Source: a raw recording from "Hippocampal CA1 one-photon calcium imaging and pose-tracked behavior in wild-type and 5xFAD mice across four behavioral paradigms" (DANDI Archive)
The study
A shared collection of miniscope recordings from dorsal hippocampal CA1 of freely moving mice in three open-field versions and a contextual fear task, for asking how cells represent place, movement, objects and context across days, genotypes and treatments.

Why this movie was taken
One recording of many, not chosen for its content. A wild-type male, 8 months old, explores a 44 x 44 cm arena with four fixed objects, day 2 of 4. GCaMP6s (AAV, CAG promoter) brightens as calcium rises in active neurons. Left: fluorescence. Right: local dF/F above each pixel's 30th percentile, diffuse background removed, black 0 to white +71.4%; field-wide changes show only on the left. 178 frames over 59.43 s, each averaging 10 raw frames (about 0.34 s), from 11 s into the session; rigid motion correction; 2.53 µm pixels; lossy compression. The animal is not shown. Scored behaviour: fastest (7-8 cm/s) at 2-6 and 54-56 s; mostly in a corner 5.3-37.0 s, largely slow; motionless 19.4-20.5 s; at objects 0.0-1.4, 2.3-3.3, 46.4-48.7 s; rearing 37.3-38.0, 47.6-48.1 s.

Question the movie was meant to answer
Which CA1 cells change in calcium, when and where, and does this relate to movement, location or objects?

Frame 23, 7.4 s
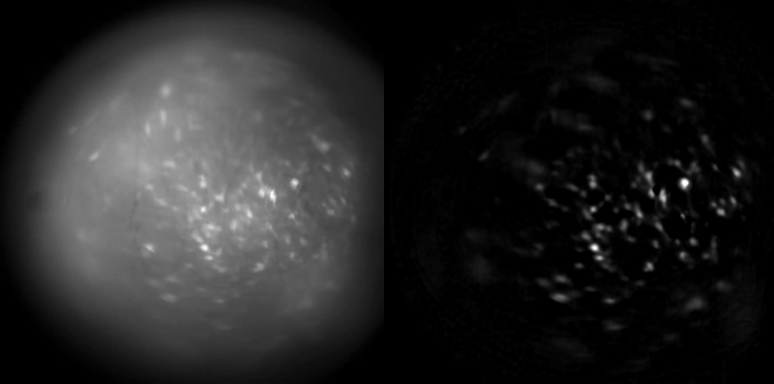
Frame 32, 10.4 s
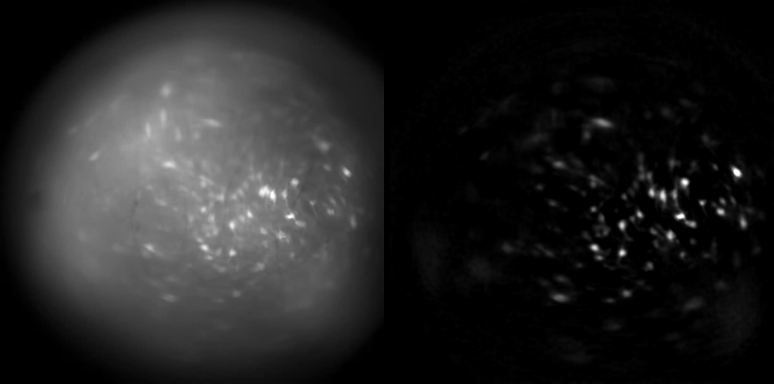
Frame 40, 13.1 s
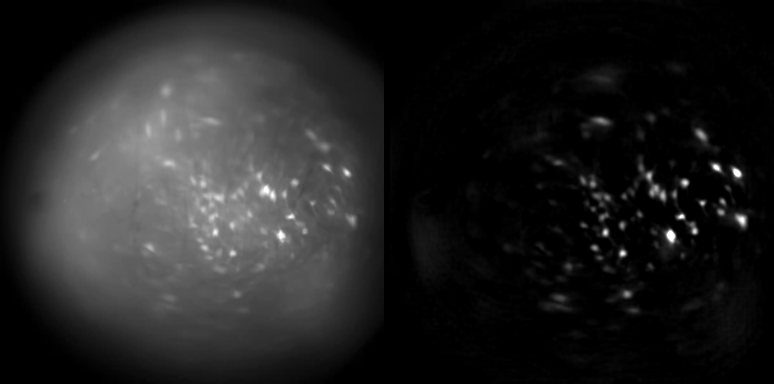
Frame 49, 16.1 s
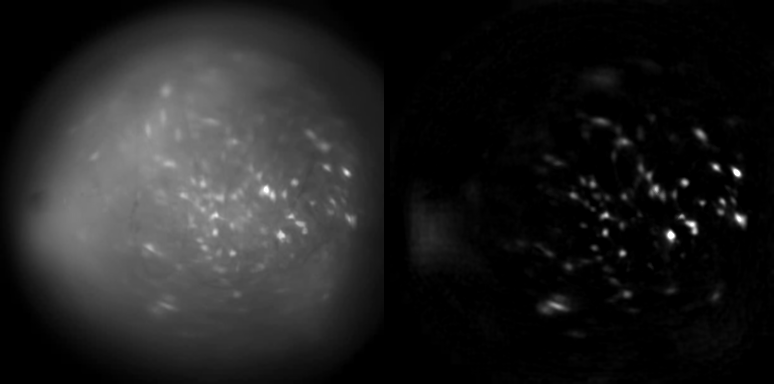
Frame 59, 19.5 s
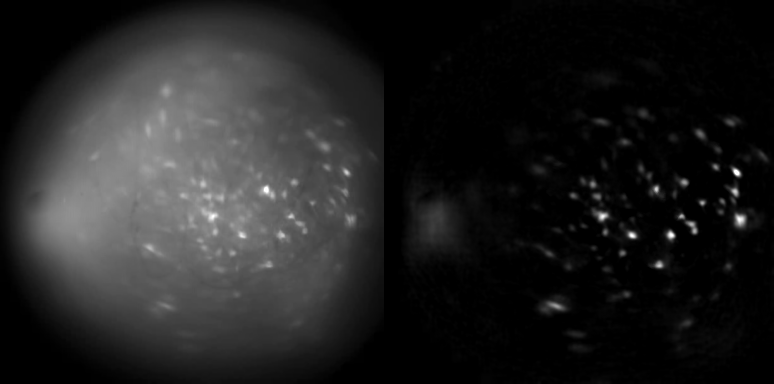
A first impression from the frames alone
Broad calcium patch travels along the tissue edge, turns inward and dies near the active sheet, with a faint precursor several seconds earlier. Frames: a soft, cell-free patch about 150 µm wide brightens at the far edge, creeps along it, turns inward after about 28 s and fades by about 37 s. A faint patch already seems present there from about 7-8 s, earlier than the 11 s onset in the notes. In the undemixed fluorescence the glow itself bulges there, so background removal did not create it. Established: slow calcium microwaves occur in CA1 after strong viral indicator expression. Inference: this may be such a wave, a glial wave or deep-layer activity. The curved path and the stop near the cell-dense region are informative, because an unhealthy-expression wave should follow indicator density whereas a glial wave need not.

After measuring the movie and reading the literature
Slow calcium wave along the hippocampal imaging edge
A soft patch of raised calcium about 150 µm wide crept along the edge of one mouse's imaged hippocampus at about 11 µm per second and similar patches returned two days later, most likely the known abnormal "microwave" linked to strong virus-driven indicator expression, although its cause was not tested.

The glow is real and it travels; its cause is untested. In the undemixed fluorescence a soft patch about 150 µm across appears at the far edge, reaches +77% at 21.8 s, creeps along the edge, bends inward at about 26-28 s and fades by about 37 s. Tracking gives 213 µm in 21 s, median 11.5 µm/s, and the kymograph is one sloped band. Patches injected along known paths are recovered within a median 11-27 µm, so the bend is not imposed by the dim rim. The faint early patch is there too, rising from about 5-7 s where other rim sites stay flat, but it is the event's lead-in, not a separate precursor.

Processing is an unlikely source. Each frame averages 0.34 s, in which the patch moves only about 4 µm; image shifts are at most 0.4 px; nothing saturates; a fixed dark spot stays still; background removal affects only the right panel. Sharpness did fall during part of the event, so a small focus contribution to brightness remains possible. Excerpting matters more: one-minute clips hide the start of the first day-4 event and give no event rate.

It recurs in this mouse. Both H33 movies show such patches, three clear left-edge events in all; 0 of 4 other mice do, although an injected patch was recovered in each. One of two day-4 events ran within a median 4 µm (max 17) of the day-2 track, while the mouse moved at 3-7 cm/s. The other kept a median 67 µm away and turned back, and the matching one faded about 50 µm short of the day-2 end. A fixed lane is therefore only a possibility.

The best explanation is the aberrant calcium microwave known in mouse hippocampus after dense AAV delivery of indicators: confined, plateau-like, 5-25 µm/s, titre dependent (PMC11265795). This mouse received AAV-GCaMP6s at about 1e13 vg/ml, the undiluted titre there. Against it stand the narrower patch, the CAG promoter and the four mice without one. Speed, form and recurrence support it over the first reader's alternatives, but no measurement here separates neurons from glia, and the reader's argument from the route fails because edge brightness reflects optics as well as indicator.

The record does not mention the event, and no source paper was found. What remains new is one more instance, with a CAG promoter and a miniscope in one freely moving mouse. The edge of this recording should be treated with caution when cells and background are extracted.

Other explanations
1. Glial (astrocyte) calcium wave, about 12%. For: CAG is not neuron-specific (established knowledge); diffuse glow with few somata. Against: nothing in the movie identifies glia. Untested and not excluded.

2. Deep or out-of-focus neuronal activity (CA3, dentate, stratum oriens neuropil) moving normally with behaviour, about 6%. For: diffuse, and a dark occluder lies in front of it. Against: smooth travel for 20 s and recurrence under different behaviour.

3. Spreading depolarization or focal seizure, about 4%. For: slow travel. Against: SD simulations cite 2-9 mm/min (33-150 µm/s; abstract only), faster than this; the patch stays compact, with no concentric expansion, rhythm or evident field-wide silencing afterwards.

4. Motion, focus, illumination, bleaching or processing artefact, about 2%. For: sharpness falls during part of the event. Against: shifts of at most 0.4 px, no saturation, present in the left panel, fixed landmarks do not move, and the patch travels.

5. Vascular or haemodynamic change, about 1%. Against: a travelling +77% rise is too large and focal (inference).

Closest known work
PMC11265795 (Masala et al., eLife 2024; opened; passages and Discussion, not every line) is nearest. Same: mouse CA1, AAV GCaMP6s at about 1e13 vg/ml, confined plateau-like patch creeping at 5-25 µm/s, in wild type too. Differs: synapsin promoter, two-photon, 200-300 µm, mostly 4-14 weeks after injection. The authors say other promoters cannot be excluded. What is left as new: an instance with a CAG promoter through a GRIN lens miniscope in a freely moving mouse, and one partial retracing of a route two days apart.

PMC12068630 (opened at search words): warns of virus titre and cites the microwave paper; no such recording in the passages read.
PMC8775446 (opened at search words): AAV-DJ-CAG-GCaMP6s in CA1 with a miniscope; no wave passage returned.
PMC10998915 (abstract only): GCaMP6s in dentate gyrus and seizures; a different harm.
PMC5784157 (abstract only): slow moving source, but in an epileptic slice.
PMC8893713 (abstract only): astrocyte signals tied to place, not a travelling patch.

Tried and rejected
- Same lane and direction every time: rejected by the second day-4 event, off the lane and reversing.
- Dying at the same place: day-2 track ends at (81,177), day-4 at (67,190), about 50 µm apart. Reverse comparison, day 2 to day 4, gives median 11 µm, max 52 (relative brightness 10 and 89).
- A wave circling the lens: no continuous band across the bottom, and on day 4 the lower-right patch barely drifts (-0.1 deg/s).
- A separate precursor: continuous with the main event.
- Link to slow corner behaviour: also occurs at 3-7 cm/s on day 4.
- Recruitment of somata at the front: spots at (110,177) and (123,190) follow the wave on day 2 but not on day 4.
- Route against indicator density: optics and vignetting confound the brightness map.
- Rim shimmer in H26 and H31 reaches 0.23 on the blob detector (H32 0.19, H06 0.07) against 0.32-0.37 in H33, with a synthetic patch at about 0.26; it did not show the sustained travel. A patch much weaker than the synthetic one could be missed there.

